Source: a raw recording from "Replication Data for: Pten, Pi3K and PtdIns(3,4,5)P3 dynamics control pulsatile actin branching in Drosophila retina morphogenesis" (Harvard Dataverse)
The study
The authors film living Drosophila retinas by confocal microscopy and compare wild-type eyes with pten3, Pi3K21B and Rac1 Rac2 mutant eyes, Rac1 overexpression and Pi3K-CAAX clones, using reporters of junctions, F-actin, myosin II, Abi, PIP3, Rac1, Pi3K and Pten. Pi3K makes the lipid PIP3 and Pten removes it.

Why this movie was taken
It is one of several wild-type recordings of GFP::Abi, the reference for pten3 and Pi3K21B mutant eyes filmed with the same marker. Grey is ubi-GFP::Abi, a subunit of the WAVE regulatory complex, which promotes branched actin. Single panel, face-on; the eye is probably pupal, exact age not recorded. Each ommatidium generally has four cone cells inside two primary pigment cells, surrounded by lattice cells and bristles. 64 frames about 60 s apart, 0 to 62.9 min; 0.106 µm per pixel is stated, but the copy shown is downscaled. No stimulus is recorded. Frames are z-aligned, smoothed projections; no drift correction is listed. The eye is curved and the slab thin, so dark edges, changing visible area and fading can reflect focus drift or bleaching; sudden whole-field jumps are probably stage, focus or animal movement.

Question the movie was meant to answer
Where is Abi in the wild-type retina, and does its level or distribution change over about an hour?

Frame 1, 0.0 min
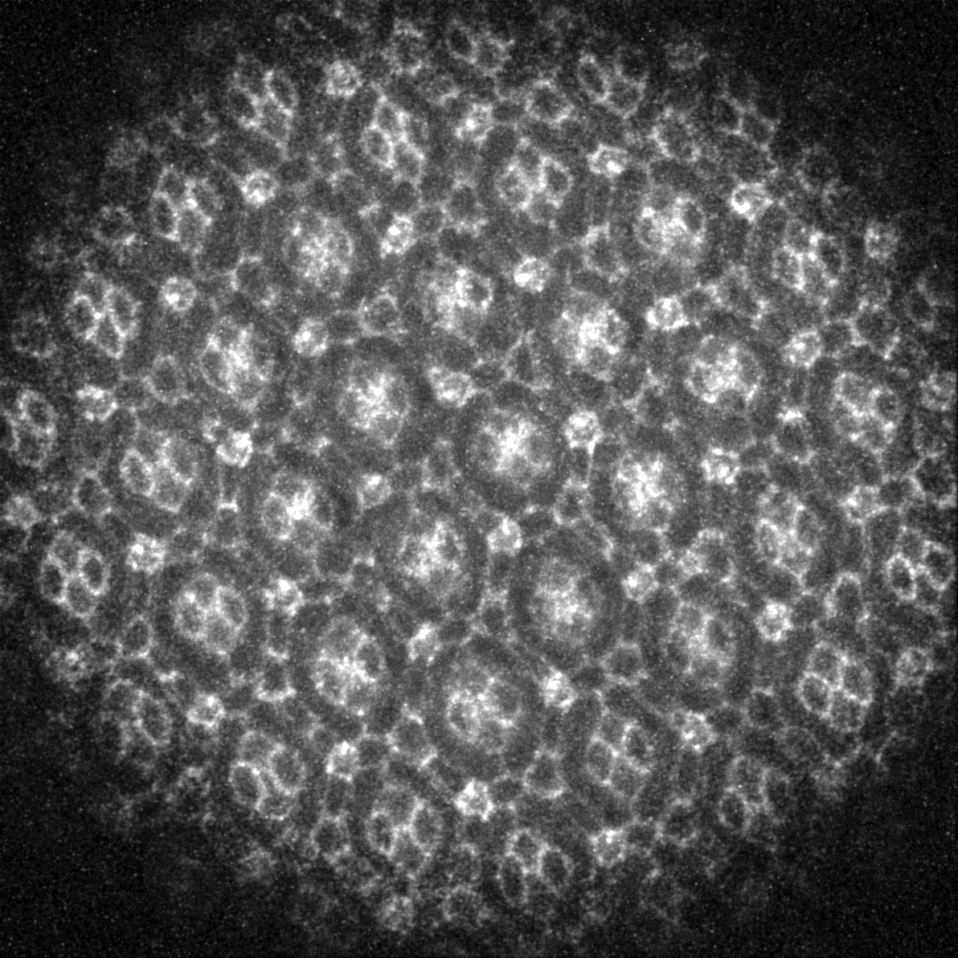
This is a living Drosophila retina, an epithelium of repeating ommatidia. In each, four cone cells sit inside two large primary pigment cells, and a lattice of narrow pigment cells and bristle groups separates neighbouring units. Abi belongs to the WAVE complex, which in other work is activated by Rac1 and drives Arp2/3 to build branched actin. Such actin can push membranes outward and help contacts expand against myosin-driven contraction. PIP3, made by Pi3K and removed by Pten, can help recruit or activate this machinery, so this wild-type eye sets the baseline for the mutants.

At the start, Abi is unevenly shared between cell types. Cone cells and the compact bristle groups carry the most, lattice cells have moderate enrichment along their outlines, and primary pigment cells appear as darker rings around the cone cells. Toward the edge of the eye, Abi outlines the four cone cells and their shared contacts; in central ommatidia it forms a more diffuse, patchy cluster. The curved eye probably crosses the slab at different cell depths, so this need not be a regional difference in WAVE regulation. The ommatidial pattern is already established. Abi marks where the complex is, not how active it is, and one frame cannot show whether it is pulsing or steady.

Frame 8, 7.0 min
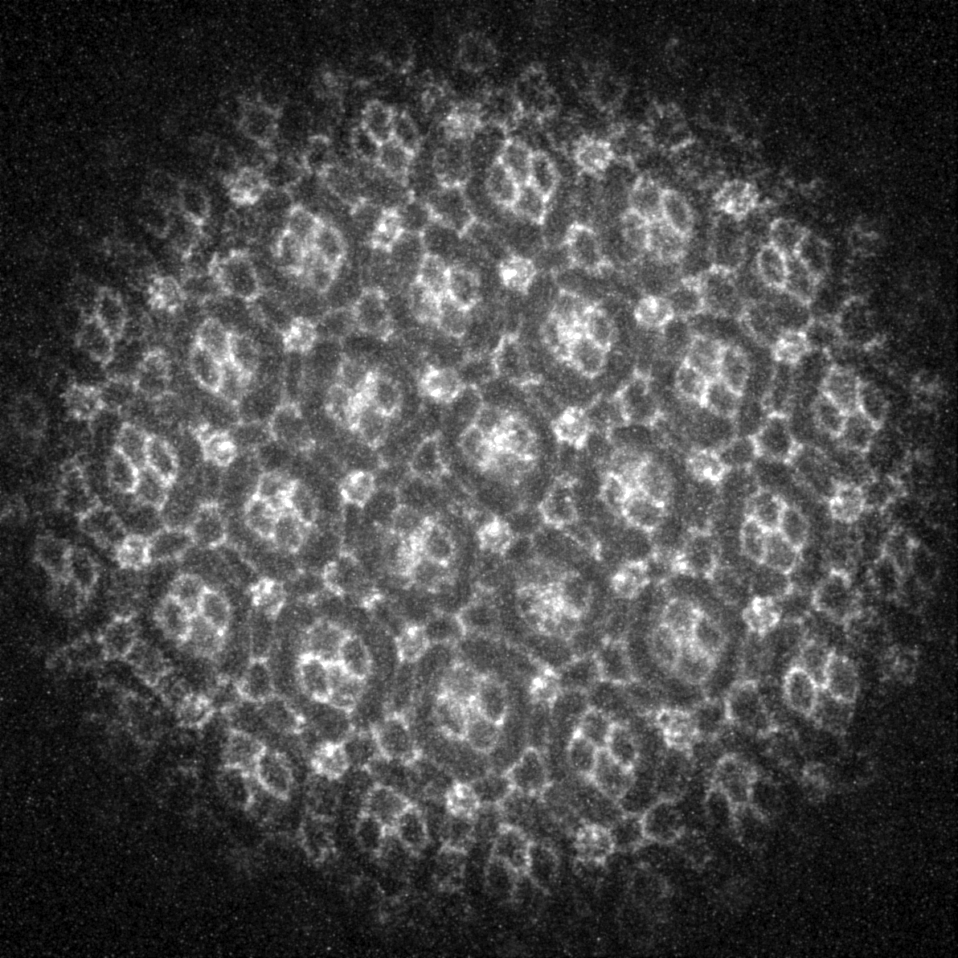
The retina keeps the same arrangement of cells and the same ranking of Abi between cell types, with cone cells and bristle groups highest and primary pigment cells low. The main change is probably where the slab cuts the cells, not a move of WAVE complex. Within a single minute, between 3 and 4 min, most ommatidia outside the very centre switch together from a patchy Abi cluster towards four outlined cone cells, while the peripheral ommatidia dim abruptly and the visible area of the eye falls by about a fifth. The change does not ramp up beforehand, and afterwards it holds, which suits a sudden focus step far better than recruitment in every cone cell at once. If the dome faces the objective, the slab has stepped outward and now cuts inner ommatidia nearer their apical junctions. That supports the earlier depth explanation: Abi lines cone-cell contacts at this level and looks more diffuse at another, probably deeper, level of the same cells.

Afterwards, Abi along individual cone and lattice contacts varies in brightness between minutes. WAVE recruitment may be fluctuating there, but no sustained gain or loss is evident, and lattice contacts show no clear neighbour exchange.

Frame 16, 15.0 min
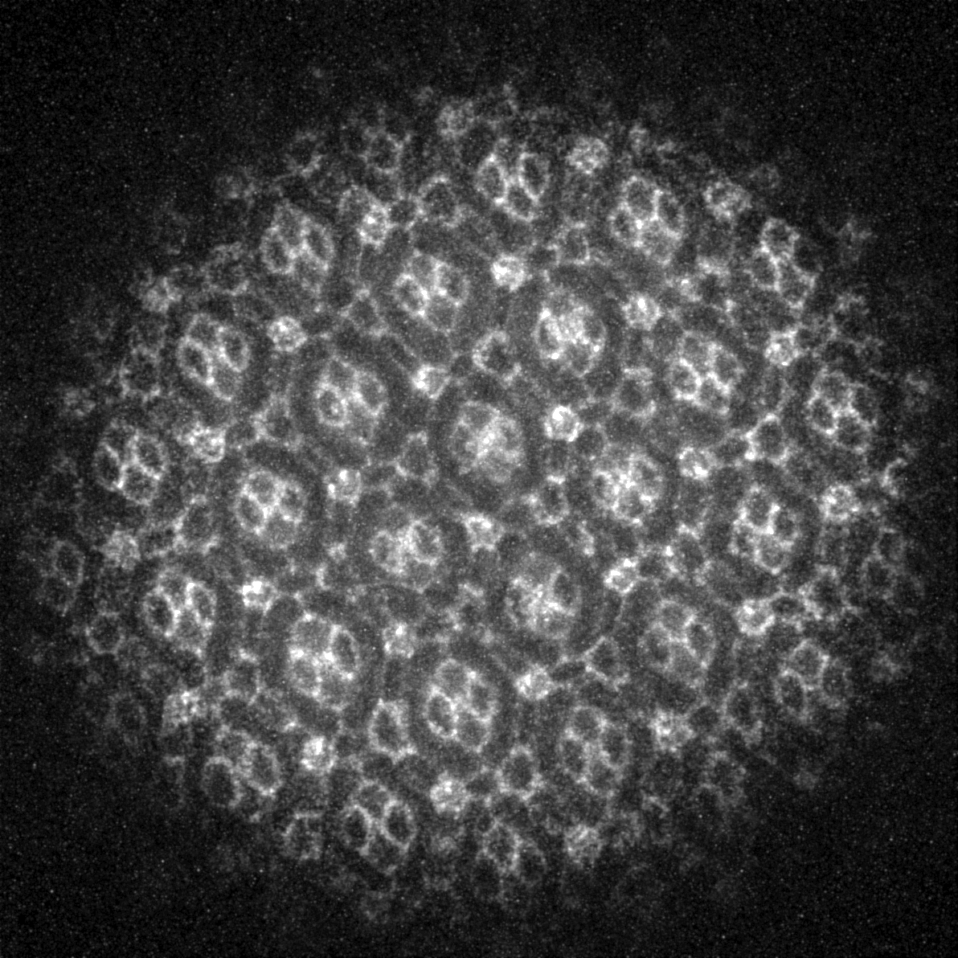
The retina keeps Abi in the same cells, with cone cells and bristle groups highest and primary pigment cells low. What changes is probably the depth sampled in each ommatidium, again mostly in one step. From 8 to 13 min most ommatidia outside the centre already show four outlined cone cells and the central ones stay patchy, with only one inner ommatidium, toward the margin that is dimming, resolving its quartet gradually at about 10 to 12 min. Between 13 and 14 min cone outlines sharpen in most inner ommatidia at once, while the peripheral ommatidia lose about a fifth of their signal and the visible area falls by about a tenth. The most central ones are still partly patchy at 15 min. A synchronous change tied to distance from the top of the dome fits another outward step of the slab better than WAVE complex moving to contacts in every cone cell.

Within this, Abi flickers locally. One bristle group carries bright spots that stand out at 11 to 12 min and then weaken, perhaps a brief burst of recruitment. Contacts around one lattice corner cell also stay bright for most of this period, brighter than the same contacts usually are. Lattice cells show no clear neighbour exchange, so the cell pattern still looks steady.

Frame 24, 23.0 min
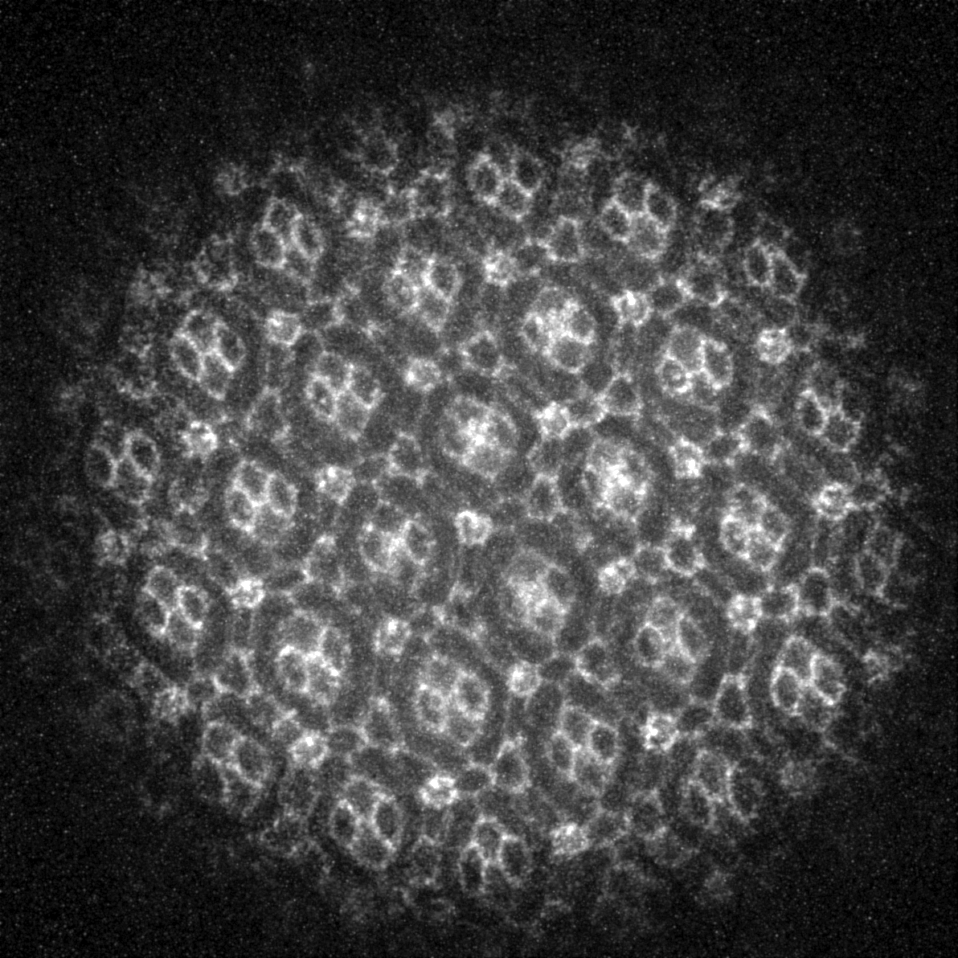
The retina keeps its established Abi pattern, and the strongest changes again fit a shift in the depth sampled, this time uneven across the eye. Along one margin, an ommatidium whose cone cells were barely visible at 15 min gains faint outlines by 20 to 22 min, and a neighbouring one becomes brighter and sharper. Meanwhile several inner ommatidia toward that margin lose clear cone-cell contacts and show denser central Abi patches, while some outlying ommatidia on other sides fade. A slight roll of the eye, bringing that margin into the slab and placing those inner cells deeper in it, would produce both changes. Because patches return where outlines had formed, the earlier sharpening was probably not a lasting move of WAVE complex to contacts.

Bristle groups stay bright and primary pigment cells low. Abi varies from minute to minute along cone and lattice contacts, perhaps through local recruitment, but these changes do not persist and no clear neighbour exchange appears.

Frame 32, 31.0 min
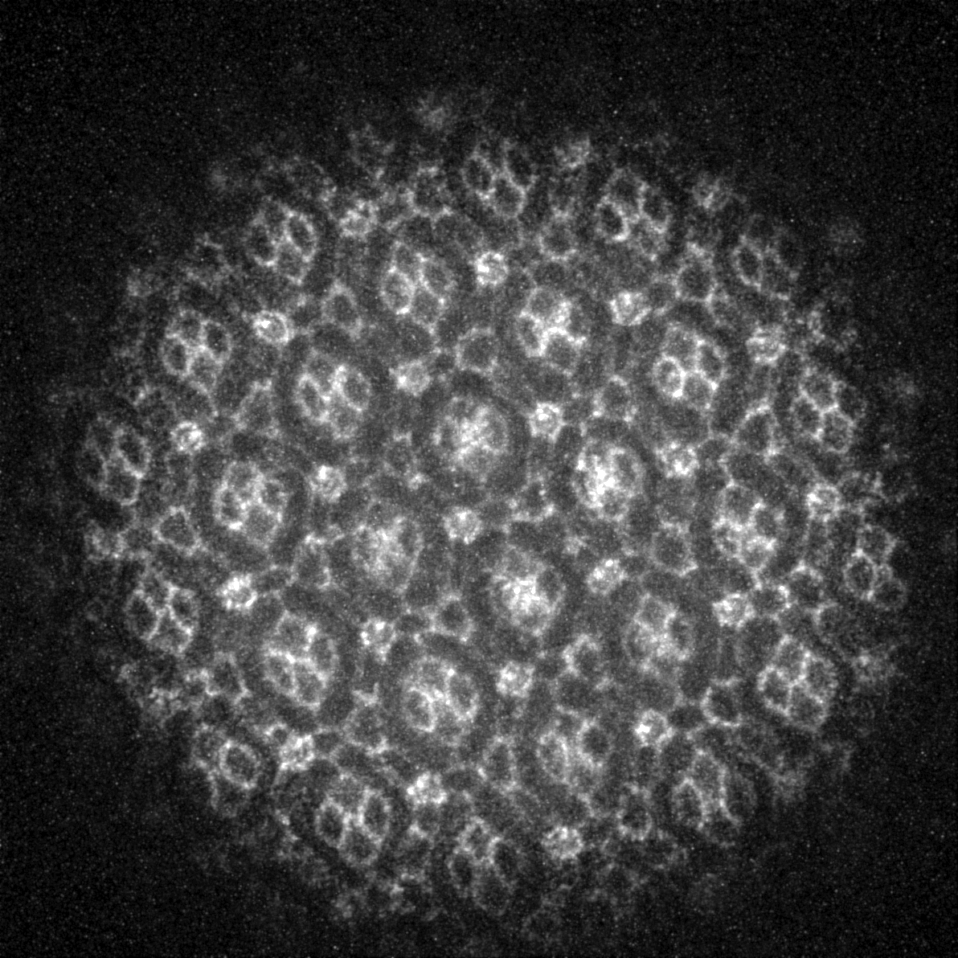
The retina keeps its baseline Abi distribution halfway through the hour, with bristle groups and cone cells still rich in Abi and primary pigment cells low. The roll inferred earlier probably continues: an ommatidium at one margin that was barely outlined at 23 min now shows distinct cone-cell contacts, and its neighbour reveals more of its quartet. Meanwhile an ommatidium between that margin and the centre loses its clear outlines to a diffuse patch, mostly by 26 to 28 min, while some others sharpen, so WAVE complex is not changing in one direction across cone cells.

The livelier sites are in the lattice. Abi stays high on contacts around one lattice corner cell until about 31 min, and a short lattice contact between two other ommatidia flares at about 28 to 30 min, reaching nearly one and a half times its usual level. These could be pulses of WAVE recruitment, perhaps driving local branched actin that supports the contact, because their surroundings do not brighten with them. Central cone-cell contacts also flicker, but no more than their ordinary minute-to-minute scatter. Lattice cells show no clear neighbour exchange.

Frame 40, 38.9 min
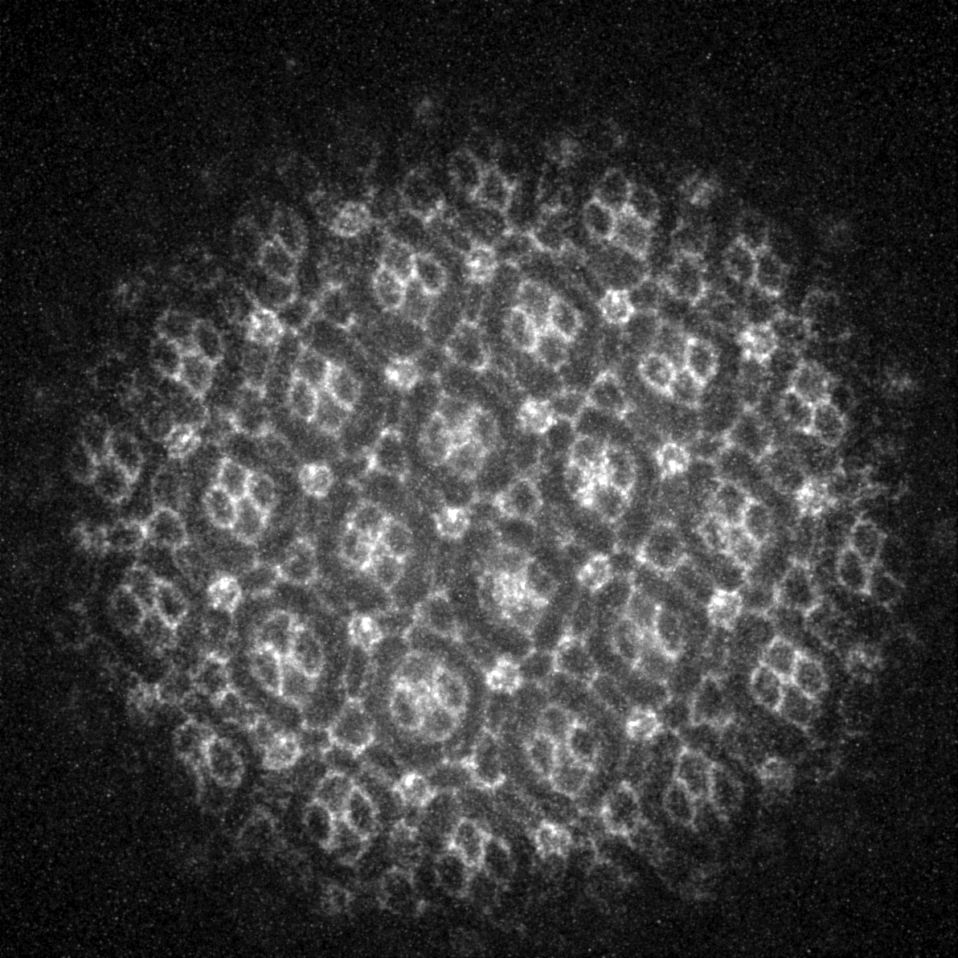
Lattice and cone cells probably recruit WAVE complex locally, on top of the continuing change in sampled depth. The clearest gain is in the lattice: Abi brightens on the border of one corner cell at about 37 to 39 min, to roughly 1.4 times its usual level, and nearby lattice contacts do not follow it. In the cone cells, one inner ommatidium shows a dense central Abi patch at about 34 min that gives way to outlined cone cells by 38 to 39 min, while the central contact of its neighbour fluctuates without a clear trend from 32 to 37 min and only begins to strengthen at 38 to 39 min. These neighbours are out of step, so a uniform focus shift cannot explain them all, but a roll of the eye changes depth differently from one ommatidium to the next and could contribute. If the local gains are real, they may renew branched actin against tension at those contacts, though Abi does not show whether the complex is active.

Ommatidia along one margin fade while the opposite side stays clear, consistent with further roll. Bristle groups stay rich in Abi and primary pigment cells low, with no sustained overall change.

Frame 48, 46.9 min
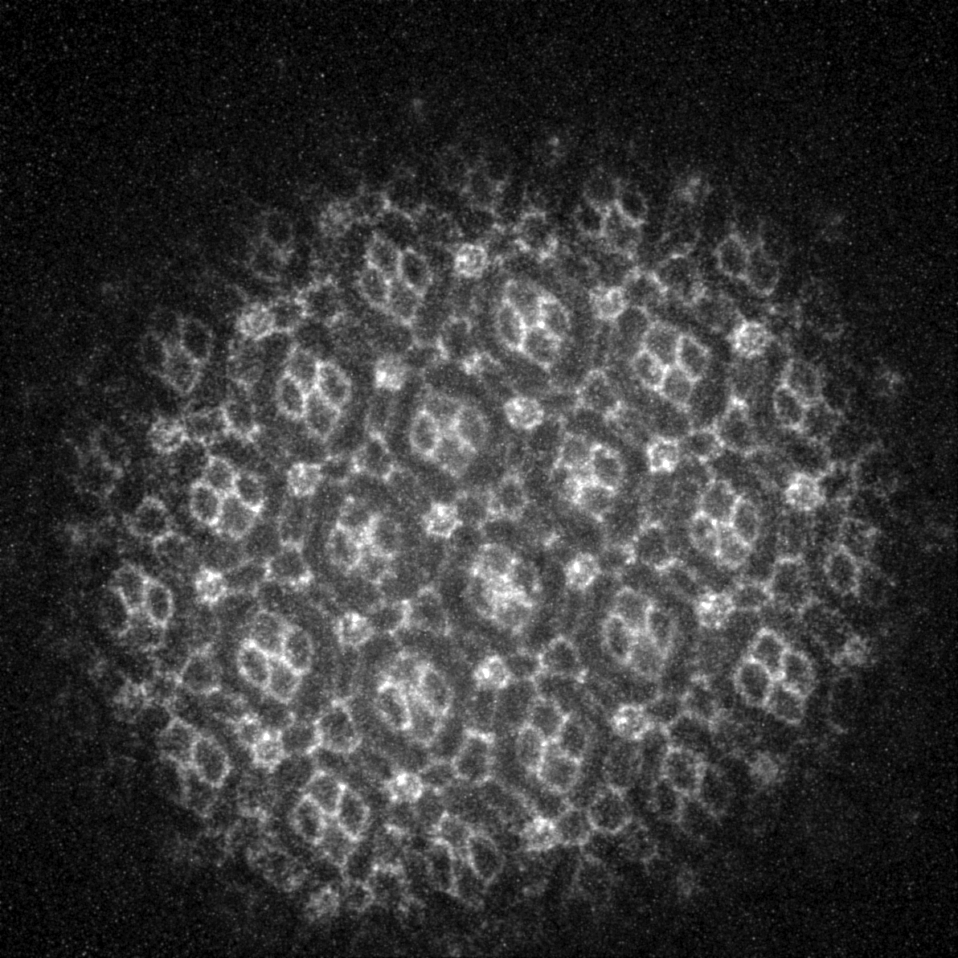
Lattice and cone cells each show a short-lived gain of Abi, while most of the slower change fits further roll of the eye. Ommatidia along one margin fade, and a near-central ommatidium next in from them goes from a dense patch to an outlined quartet, as expected when that side of the dome falls away and the slab meets its cone cells nearer the junctions. Bristle and lattice cells near the opposite margin stay clear.

Briefer changes are better candidates for real WAVE recruitment. Around one lattice corner cell, Abi builds on the border from about 39 min, peaks at 40 to 42 min at roughly one and a half times its starting level, and is back down by about 46 min, while the bristle group and cone cells beside it show no such pulse. In one inner ommatidium the central cone-cell contact that had begun to strengthen peaks at about 40 min and is back to its usual level by 43 min. Any branched actin this builds would probably be renewed within minutes, though small depth changes still compete as an explanation for the cone contact. Lattice cells show no clear neighbour exchange, and Abi's ranking between cell types holds.

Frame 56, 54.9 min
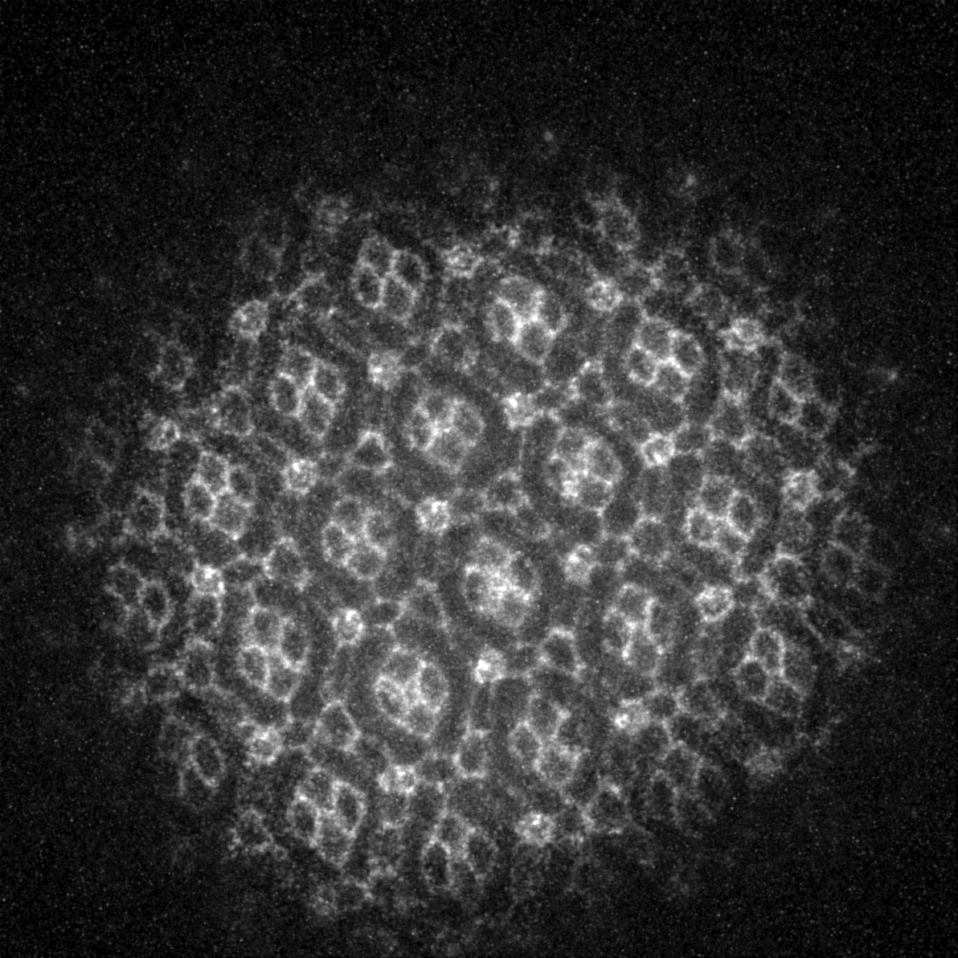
Cone cells continue to shift between patchy and outlined Abi, and sampled depth still explains much of this. Two neighbouring inner ommatidia turn patchy together at about 50 to 52 min, then show clearer cone-cell outlines by 54 to 55 min, while the one next to them toward the centre keeps its dense patch. Ommatidia and a bristle group at the nearby margin dim, as expected if that side is leaving the slab, so this need not be a loss of WAVE complex.

Better candidates for local recruitment lie in the lattice. Abi rises on a contact beside one corner cell from about 48 to 52 min. The corner cell that pulsed near 41 min brightens again from 54 min, now as an arc along one side. A repeat at the same cell, about a quarter of an hour later, suggests that some lattice cells recruit WAVE complex in pulses. A compact Abi focus on one side of one of those two cone clusters, clearest at 53 to 55 min, is a weaker candidate, since spots nearly as bright appear in that cluster at other times. Any of these might mark short-lived branched-actin assembly, but Abi alone does not show activity.

Lattice cells show no clear neighbour exchange. Primary pigment cells remain low in Abi, so the wild-type distribution holds.

